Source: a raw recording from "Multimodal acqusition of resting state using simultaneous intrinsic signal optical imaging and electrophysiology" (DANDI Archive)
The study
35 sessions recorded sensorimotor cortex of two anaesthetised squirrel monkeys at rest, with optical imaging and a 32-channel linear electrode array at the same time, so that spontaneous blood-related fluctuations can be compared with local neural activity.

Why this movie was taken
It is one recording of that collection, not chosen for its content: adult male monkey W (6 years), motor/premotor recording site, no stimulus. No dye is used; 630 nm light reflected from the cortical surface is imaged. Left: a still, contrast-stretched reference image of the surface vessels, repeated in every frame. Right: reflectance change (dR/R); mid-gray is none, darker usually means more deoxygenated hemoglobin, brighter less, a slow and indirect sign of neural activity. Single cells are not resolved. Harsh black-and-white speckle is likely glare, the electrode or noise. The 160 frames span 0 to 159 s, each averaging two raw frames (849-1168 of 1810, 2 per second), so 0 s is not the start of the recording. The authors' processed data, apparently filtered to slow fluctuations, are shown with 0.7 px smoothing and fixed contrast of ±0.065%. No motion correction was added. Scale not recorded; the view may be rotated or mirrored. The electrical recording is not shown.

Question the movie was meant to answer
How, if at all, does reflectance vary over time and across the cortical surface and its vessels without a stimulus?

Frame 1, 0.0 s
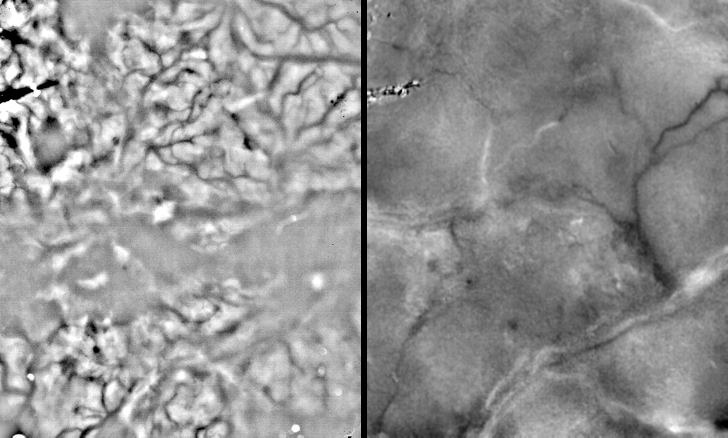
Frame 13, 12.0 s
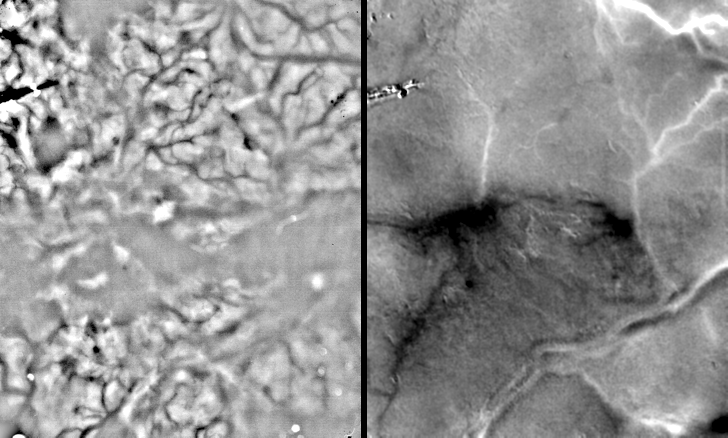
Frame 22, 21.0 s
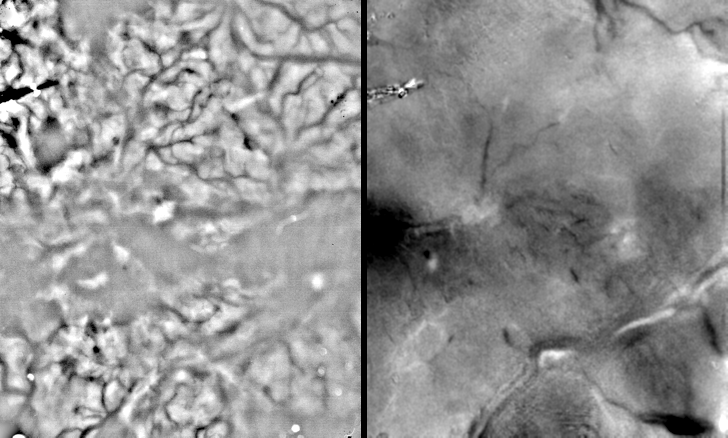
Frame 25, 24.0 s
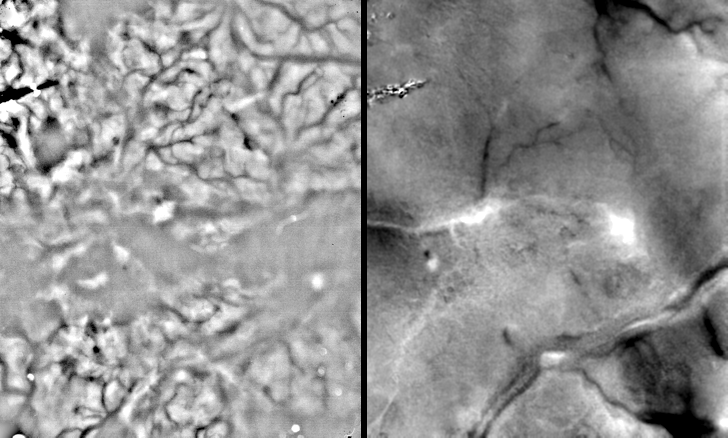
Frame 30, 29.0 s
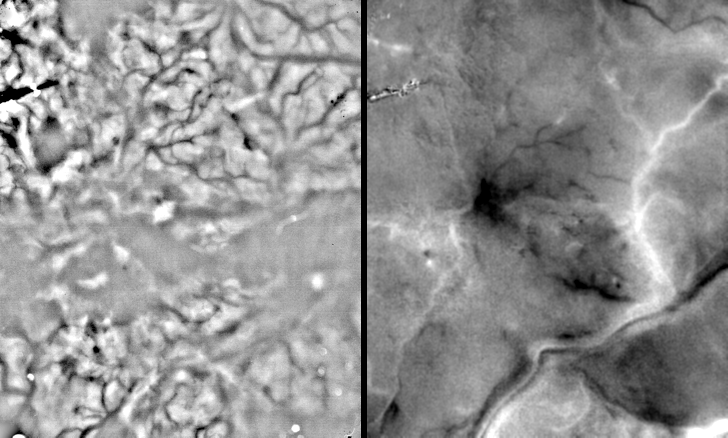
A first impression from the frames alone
The branching vessel may be an artery whose dilation supplies the mid-field patch, not a neighbouring vein in opposite phase. Seen: the branching vessel is usually dark when the converging branches or patch are bright (about 4, 36-40, 45-49, 95-96 and 109-113 s), and bright when they are dark (about 12-13, 29-31, 82-91 and 129-131 s). The earlier analysis gave r = -0.82 for the bend against the lower converging branch, but about -0.1 for the trunk. The vessel is often a sharp line with little halo (4, 49, 95 s), whereas the junction darkens with a wide halo. Established: an artery holds little deoxyhemoglobin, so at 630 nm its signal should mainly follow volume. Dilation darkens it, while tissue downstream becomes oxygen-richer and brighter. Inference: the strong, place-specific opposition may be a supply relation that the notes read as venous territories out of step. This would also undercut the tissue-then-vein lags reported for this vessel. Exception: at about 154 s the vessel and the converging branches are dark together. Subtraction of a shared signal could also add opposition.

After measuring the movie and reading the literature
The suspected artery looks more like a vein
In one resting-monkey recording a branching brain-surface vessel brightens when the cortex beside it darkens, but the vessel looks dark in red light, so it is more likely a vein draining another patch than an artery feeding this one; blood flow was not measured.

First, what could not be tested: vessel type, flow and diameter, because there is no green-light image, flow map or unfiltered data. My flow-related test came out mixed.

In this movie a branching surface vessel and the cortex beside it do change in opposite directions: r=-0.82 with the lower branch and -0.85 with the junction, in each third of the clip, beyond 5,000 surrogates. Two details of the note fail. At 154 s they are still opposed at the measured points. The vessel is not sharper or less haloed when dark: ratio and width hardly differ in 3 of 3 segments.

Is it an artery feeding the patch? More likely not. At 630 nm an artery should be faint. The vessel's upper part is dark in this movie's own reference, and a dark tree lies in its place in 2 of 2 other sessions of monkey W with sharp references, although the 870 alignment is weak and no known artery was available for comparison. It also shares its sign with the tissue around its own branches, as a draining vein would.

Where does its signal go? Here it continues as a strip on one side of the larger vessel beyond the junction and is nearly missing upstream, as a tributary's blood would. Against surrogates this held for 2 of 3 seeds here, failing for the bend (p 0.11), for 2 of 3 in 860 and 0 of 3 in 870; nearby tissue gives a similar difference. It is suggestive only. Lags do not decide: they vary along the stem, and inverted patch tissue leads the bend too in 5 of 6 points.

So neighbouring drainage territories remain the better reading, at about 80% for vein. The opposition may be partly made by processing. The mean of each frame is nearly constant in six of six movies, and a shared signal of about 0.02% would bring r to zero. Removing a global mean is known to push correlations negative (PMC4923135). Averaging two frames and slow filtering also smooth the traces; the surrogates keep that smoothness. The clip is an excerpt of 160 s. In other sessions the opposition is absent or weak (860, 870) or only approximate (880), at best 1 of 3, so it is not shown to be a fixed supply relation.

The record reports none of this, and no paper on the dataset was found. The nearest opened paper, PMC12272202, already shows opposed slow signals in large vessels, including some vein pairs, in human fMRI. What is left is one optical example in a monkey.

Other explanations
(a) Artery whose dilation supplies the patch, about 12%. For: strong near-zero-lag opposition; strip test weak. Against: dark in red reference in this and 2 of 2 other sessions; same sign as its own territory; vessel fluctuates in 860 and 870 without clear opposition to the patch. The width test found no dilation but is too coarse to exclude it.
(b) Opposition made mostly by removal of a common signal, about 35%; overlaps with the main explanation. For: near-constant frame mean in six of six movies; about 0.02% common signal cancels it; weak repeat. Against: the negative area is a compact, sharp-edged patch, and random pairs average r +0.05, so removal alone does not choose this pair.
(c) Superposed artery and vein, about 8%. Not resolvable here.
(d) Motion or focus, under 5%. Both polarities are equally wide; no registration test was made on raw frames.

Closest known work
Nearest opened: PMC12272202 (passages read), resting human fMRI. Same: slow fluctuations of large vessels, artery-vein anti-correlation, and some opposed vein pairs. Differs: 3 T BOLD, whole brain. Left over: opposed signals of a single pial vessel and an adjacent patch seen optically in a monkey; a new example, not a new kind.
PMC4923135 (passages read): global-mean removal forces correlations negative. Same: the caveat here. Differs: fMRI.
PMC12715225 (passages read): rat optical spectroscopy; vasomotion follows arteries in total hemoglobin, deoxyhemoglobin aligns more with draining veins. Same: spontaneous optical signal by vessel type. Differs: about 0.1 Hz, rat, no opposed territories in the passages.
PMC10622145 (passages read): macaque motor cortex at 630 nm; major vessels darken while the rest brightens or is unchanged. Same: method and opposite sign of vessel and tissue. Differs: task-driven.
PMC11931294 (passages read): a draining vein falls before cortical vessels rise. Differs: locomotion in mice, total hemoglobin.
Searches on streams in pial veins found nothing close.

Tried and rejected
Automatic whole-field registration of 860 and 870 scored 0.10-0.16. Landmark start gave 0.36 for 860 (shifted null max 0.15) but 0.17 for 870 (null max 0.20), so 870 rests on the visible overlay and dark profile. The 880 match (0.40) is approximate and its reference blurred. The 870 and 880 lower-stem seeds in a check lie in or beside broad tissue signals and are not used as evidence for a strip. In 880 the native strip was weak near the junction (0.05-0.10) and rose to 0.40 only farther down. Strip called the most telling test in my first draft: withdrawn after a check. Lag along stem and width against brightness: not decisive. Fluctuating ridges lie on dark reference pixels in 71% and 67% of cases against 39-41% of background, electrode included; no known artery as positive control. A thick dark vessel at top right of the main reference has no matching fluctuation line; type unknown. A check failed and a check stopped before its last test.

